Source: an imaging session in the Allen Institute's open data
# Between flashes, the inhibitory cells of visual cortex hold a level set by the recurring picture

A mouse watches photographs flash on a screen, with plain grey in between. The grey is always the same, but the inhibitory neurons of its primary visual cortex do not treat it that way. In this session each of eight familiar pictures left its own pattern of inhibitory activity, which lasted through the blanks. One picture lifted most of the population for as long as it kept recurring, although its flashes evoked a smaller response than average. More than a second after a picture had gone, the cells still showed which one it had been.

The session holds a second surprise. After 35 minutes the mouse began to give up its task, and over the same minutes the deep cells grew about 60% brighter. This looks like a surge of inhibition, but much of it is probably optical.

## The circuit and the experiment

Cortical inhibitory neurons fall into a few families, known from other work. Parvalbumin cells inhibit the bodies of excitatory neurons, and somatostatin cells inhibit their dendrites. VIP cells, common in the upper layers, mainly inhibit somatostatin cells and are inhibited by them in return. Layer 1 has further types of its own. More activity in inhibitory cells therefore need not mean more inhibition of the excitatory ones.

This four-month-old male mouse carried the calcium indicator jGCaMP8s in inhibitory neurons of all families. The recording followed 599 cells at eight depths from 41 to 305 µm, about 9.5 times a second. The families were not labelled separately, so every assignment below is an inference. Activity is given as percentage change in fluorescence (ΔF/F), and ± marks a standard error.

Pictures from the mouse's training set appeared for 250 ms every 750 ms. One picture repeated for a block, typically 13 flashes, and the mouse earned water by licking when it changed. Occasionally a flash was skipped. Five minutes of grey screen preceded and followed the hour-long task, and a film ended the session.

In the first 35 minutes, called early here, the mouse caught 101 of 106 changes. In the last 19 minutes, called late, it caught 21 of 109. It ran for 89% of the session and hardly slowed when it stopped working, averaging 30 cm/s early and 24 cm/s late. No pupil or eye measurements were available, so running and licking are the only guides to arousal.

## Two populations take turns

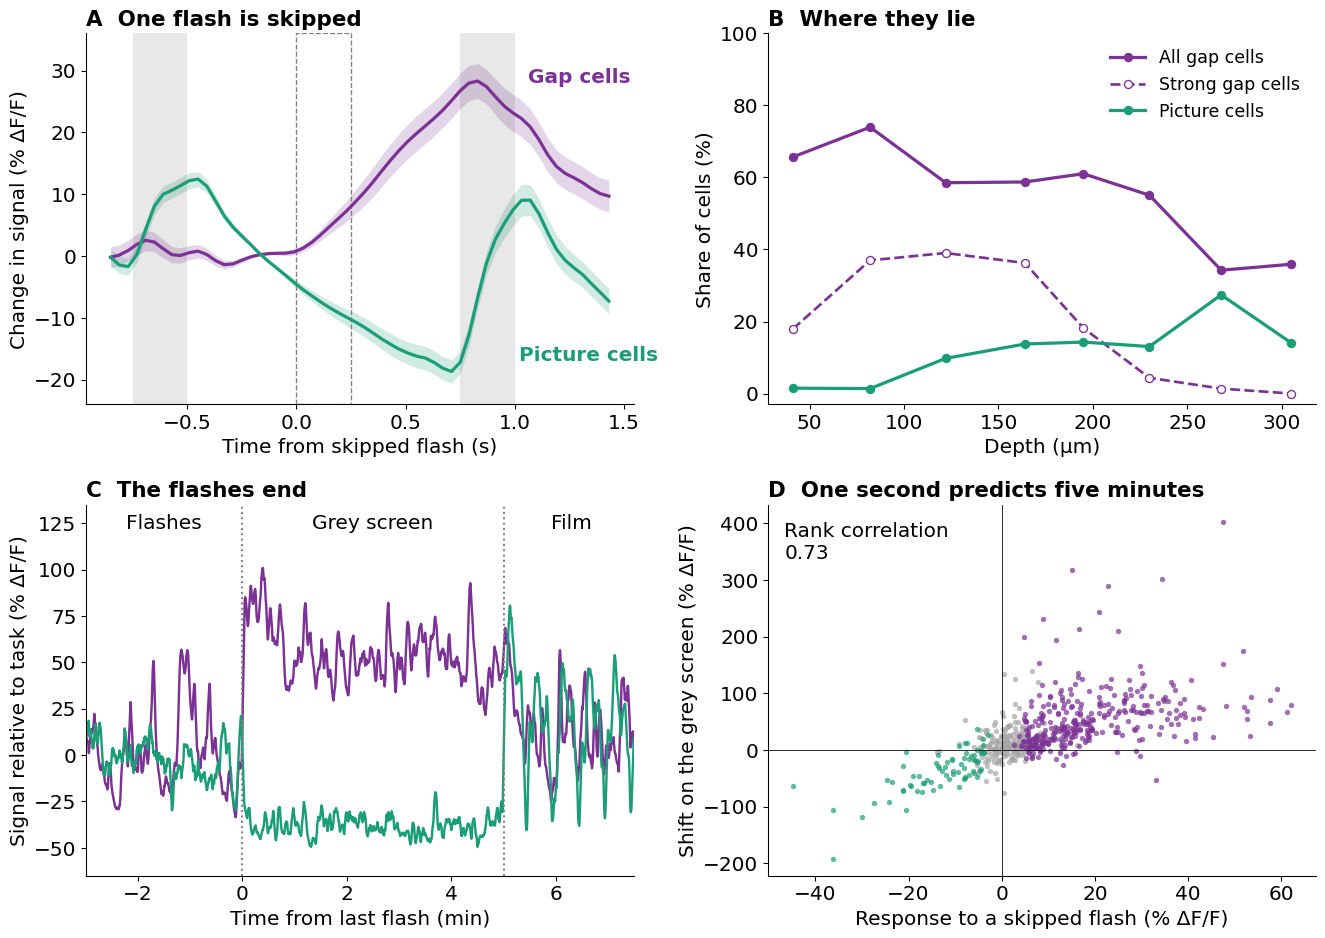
*Cells were sorted by their response to early skipped flashes; panel A shows them on separate, late ones. Grey bars are flashes and the dashed box is the missing flash. Coloured bands are standard errors.*

**1. Over half the cells climb when a picture fails to come.** During a skipped flash, 331 cells (55%) rose, by 19% on average. I call them gap cells. Another 72 (12%), which I call picture cells, were driven by each flash and sank by 13% without it. The groups are two sides of a continuum, and most cells between them also answered flashes. Ordinary flashes posing as skipped ones produced almost no gap or picture cells. The split was stable: 96% of these cells moved in the same direction late in the session. Changes in running did not explain the rise, and 279 gap cells kept it when the glow of surrounding fibres was subtracted in full.

The two groups lay at different depths. Strong gap cells, those rising by more than 20%, made up 37% of the cells between 82 and 164 µm, but only one of the 151 cells in the two deepest planes. Picture cells were nearly absent from the top two planes (2 of 140) and commonest at 268 µm (27%).

VIP cells are known to ramp up between familiar pictures and during skipped flashes in this task (Garrett and colleagues, eLife 2020). The strong gap cells match them in behaviour and depth, and the picture cells are plausibly somatostatin cells. But 55% is far more than the usual share of VIP cells, and two thirds of the cells at 41 µm, in layer 1, also climbed. The rise probably extends to several families.

**2. The response to a skipped flash looks like the start of a state that lasts minutes.** The climb could be an error signal, announcing that an expected picture is missing. Yet 215 of the gap cells were already climbing before ordinary flashes, and when the task ended they climbed and stayed up. Over five minutes of grey screen they averaged 55 percentage points above their level in the preceding five minutes of the task, and were still 48 points above it in the final minute. Picture cells fell by 38 points and stayed down. Running barely differed (28 against 26 cm/s). The late brightening inflates these sizes: relative to the cells' own late level, the shifts were about +35% and −21%.

Across cells, the response to one skipped flash predicted the shift on the grey screen (rank correlation 0.73). The film then reversed the balance, lowering 88% of gap cells and raising 93% of picture cells.

The simplest reading is that pictures suppress gap cells, and a skipped flash gives them time to recover. This fits the known opposition between VIP cells, which prefer weak stimuli, and somatostatin cells, which prefer strong ones (Millman and colleagues, eLife 2020).

Two observations limit that reading. On the grey screen before the task, picture cells were low as expected, but gap cells averaged only about 5 points above their level in the first task minutes. Nine in ten did fall when the flashes began, but the mouse also slowed then. The height of their state may depend on arousal or on past stimulation. Also, a larger response of picture cells to one flash did not predict a smaller climb of gap cells afterwards (correlation 0.04). The recording does not show that one group directly silences the other.

## Each picture leaves its own background

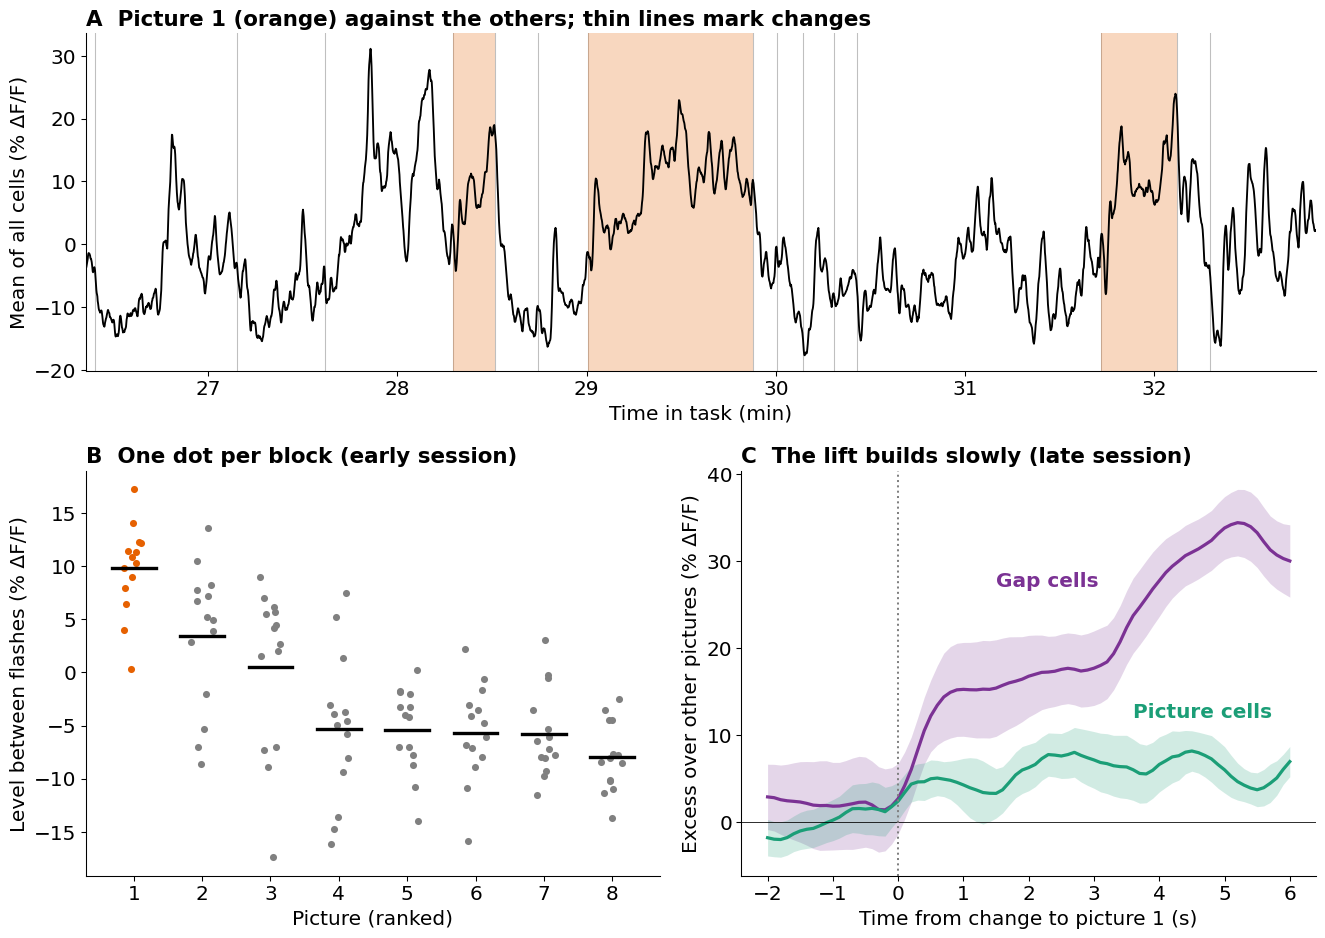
*Levels are relative to a five-minute running mean. Panel A is an example stretch, B shows all 112 early blocks, and C averages 12 late changes to the top-ranked picture.*

**3. The identity of the picture sets the level of activity between flashes.** Consider only the last quarter second before each flash, when the screen has been grey for at least 250 ms. The identity of the repeating picture explained 55% of the block-to-block variance in the population's mean level in that window. Shuffled labels explained 6%, and running speed 4%. Three pictures raised the level, while the other five were indistinguishable. The effect recurred late in the session (53%), with much the same ordering of pictures.

One picture, number 1 in the figure, stood out. Early on, it held the population 13.5 points above the other seven, nearly four times the response to an ordinary flash. Of all cells, 84% were higher with it than with the others on average. The lift built slowly, from 4 points after the first flash to 11 after the sixth. It was large in gap cells (18 points) and almost absent in picture cells (1 point). Late in the session it reached about 31 and 8 points.

The lift did not come from a stronger visual response. This picture evoked one of the two smallest onset responses, 2.7% against as much as 5.8% for others. Across the eight pictures, onset response did not predict background level.

Running was the same with this picture as with the rest early in the session, at 36 cm/s. Changes in blood volume can mimic slow neural signals (Yogesh and colleagues, eLife 2025), but they should affect intermingled cells alike, and gap cells and picture cells at the same depths behaved differently. Arousal may contribute: late in the session the mouse did run faster with this picture, at 33 against 24 cm/s.

My guess is that this picture offers little contrast to the patch of cortex recorded, and so suppresses the gap cells least. In support, the cells it lifted most tended to be those lifted most by the long grey screens (rank correlations 0.44 and 0.52). Against the simplest version, picture cells responded to it about as well as to other pictures. The photographs were not available to settle the matter.

**4. The picture-specific pattern survives a skipped flash.** Each picture also left its own pattern of higher and lower cells. From a single ordinary blank, that pattern identified the preceding picture 99% of the time in held-out blocks, where chance is 12.5%. At the end of a skipped flash, 1 to 1.25 seconds after anything had been on screen, it still did so in 77% of 115 cases. Removing the overall level at each depth did not hurt (80%).

Calcium signals outlast spikes, so some persistence is expected. In picture cells the pattern lost half its strength between 0.35 and 1.2 seconds after the picture, which could be passive decay. In gap cells it kept 89%, and about half remained even after two flashes of a different picture. Their signal is able to fall faster than that, since their response to a skipped flash halved within about 0.55 seconds of the next picture.

Gap cells thus seem to carry a trace of the last few seconds of viewing. Adaptation in the retina, thalamus or nearby excitatory cells could supply it, as a kind of afterimage, and so could slowly clearing calcium built up over many flashes. Such a trace could help a circuit compare one flash with the next, but nothing here shows that the mouse uses it.

## Changes, misses and rewards

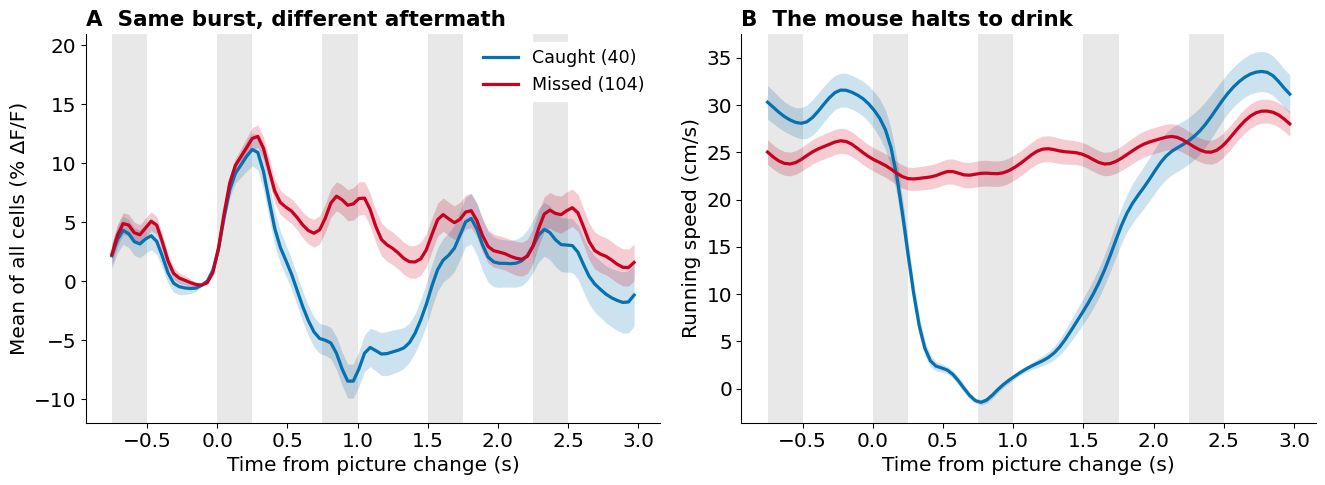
*Caught and missed changes after minute 35, when both were common. Grey bars are flashes.*

**5. The cells signal a change whether or not the mouse acts on it.** Early in the session, a new picture evoked a mean response of 9.6%, against 3.5% for a repeated one. Seventy percent of cells responded significantly more to the change (43% with the surrounding glow subtracted in full), and almost none responded less. The extra response was largely confined to one flash: on ignored changes late in the session, successive flashes gave 10.8%, 3.2% and 3.9%. Rapid adaptation of inputs specific to each picture would produce this.

Caught and missed changes evoked nearly the same burst, 9.9% and 10.6%. With picture, speed and time accounted for, catching added only 0.6 ± 1.2 points. The change signal was still reaching these cells after the mouse had stopped answering it, so the lapse probably arose further along the path to action.

A longer blank fooled the working mouse. It licked at 62% of the pictures returning after a skipped flash, against 13% of ordinary repeats. Picture cells, however, did not treat these as new. They rose further than usual, but from a signal that had had longer to fade, and to a lower peak. With that fading allowed for, a returning picture added about 16 points, an ordinary repeat 15 and a real change 21. Nor did the level of the gap cells just before an ordinary flash predict mistaken licks.

**6. Stopping to drink suppresses four cells in five.** About a second after an early caught change, 481 cells (80%) fell below their previous level (63% with the glow subtracted in full), and the population mean dropped by 10%. Gap cells and picture cells fell together. The dip grew with depth, from a median of 4% at 41 µm to 14% at 305 µm, where 96% of cells took part. Missed changes produced no dip. Very few cells were convincingly excited: 34 appeared to rise, but only four did so before correction for surrounding glow, all at 41 µm.

The mouse halted for each reward, and running is known to raise activity in all three main inhibitory families during visual stimulation (Pakan and colleagues, eLife 2016). Halts without licking or water, mostly late in the session, gave a dip of 6%, close to the 8% after rewards in the later part of the task. Loss of the drive from running probably explains much of the suppression. Early rewards lowered activity more than speed alone predicted, so drinking may add to it. Movement of the brain during halts cannot be fully excluded.

## What changed when the mouse gave up

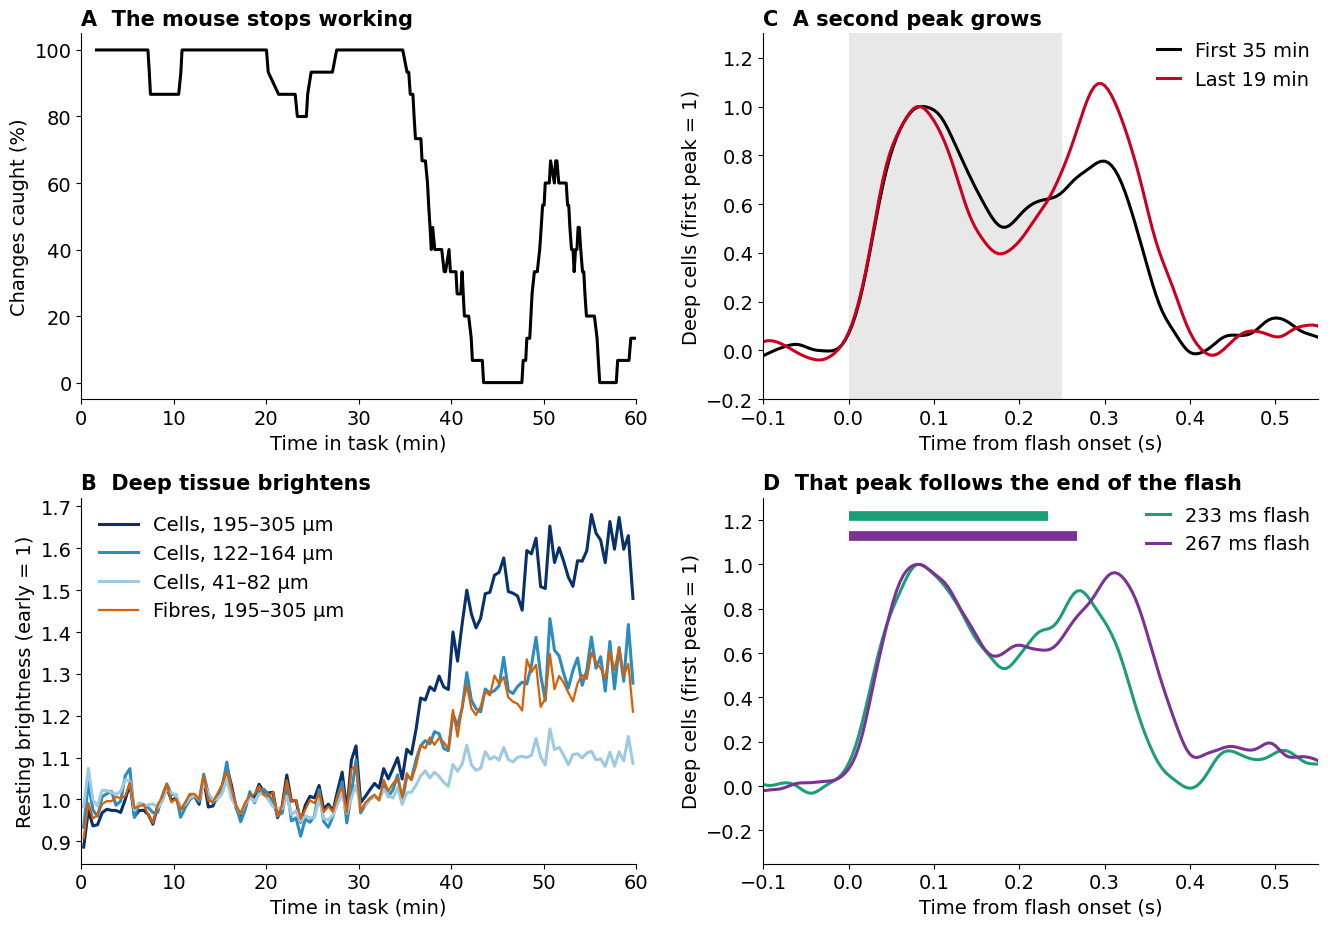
*Resting brightness is the level a cell returns to in its quietest moments. Panels C and D show responses to repeated pictures at 230 µm and deeper; D uses early flashes. Bars mark the flash.*

**7. The tissue brightened, most of all at depth.** Resting fluorescence was steady for half an hour, then climbed between about minutes 32 and 45. Cells gained 10–12% in the top two planes, 27–38% in the next two, and 53–60% from 195 µm down. The mouse's performance collapsed over almost the same interval.

It is tempting to conclude that rising inhibition shut the behaviour down, but the evidence points elsewhere. The fibres between the deep cells brightened too, though only by about 30%. Deep picture cells, which are at their quietest on a grey screen, were about twice as bright on the final grey screen as on the first. The cells whose resting level grew most also had the most enlarged visual responses (rank correlation 0.66), as if their signals had been multiplied. The gain varied across the field of view. And when the mouse resumed work between minutes 49 and 55, catching 19 of 36 changes, the brightness stayed up. The focal planes ended within 4.5 µm of where they began, so a simple drift of focus is unlikely.

An effect that grows with depth suggests that the overlying tissue became clearer. One speculative cause would also explain the timing. The mouse had earned 0.73 ml of water by minute 35. Absorbing it could both end thirst and slightly swell brain cells, which would reduce the scattering of light. Hydration was not measured, however, and the four deep planes, which brightened about equally, probably shared one of the microscope's two beams. A change in the instrument or a slow rise in resting calcium remains possible.

**8. The response to a picture's disappearance grew stronger.** Deep cells answered each flash with two peaks, about 0.08 and 0.29 seconds after onset. The second marks the end of the picture. Early in the session some flashes ran slightly short or long, 233 or 267 ms, and the longer ones delayed the second peak by about 40 ms while leaving the first in place. A rhythm started by the picture's onset would not shift in this way.

Early on, the second peak was 0.76 times the size of the first (95% interval 0.68–0.84). Late, it was 1.07 times (0.96–1.19), a change of shape that brightening alone should not produce. The ratio rose for seven of the eight pictures, and the growth remained after allowing for running speed and flash length. It also appeared in the upper planes, but not in deep picture cells.

The ratio dipped to 0.87 when the mouse went back to work, but partly because different pictures were showing. With pictures weighted equally it was 0.96, against 1.04 and 1.19 in the idle spells on either side. A less attentive cortex may respond more to the ends of stimuli, but this session cannot separate engagement from the passage of time.

## What this adds up to

In this one mouse, the inhibitory network carried signals on several timescales at once. A brief burst marked each new picture, regardless of what the animal did next. A dip of about a second accompanied each halt for water. Beneath both lay a slow balance between a large, mostly superficial population that rises when the screen is empty and a smaller, deeper one that pictures drive.

The blank between flashes was therefore no neutral baseline. Each picture arrived in a circuit whose inhibitory cells were still set by the pictures before it. Whether that setting makes the excitatory cells more or less responsive depends on whom the gap cells inhibit, which this recording cannot show.

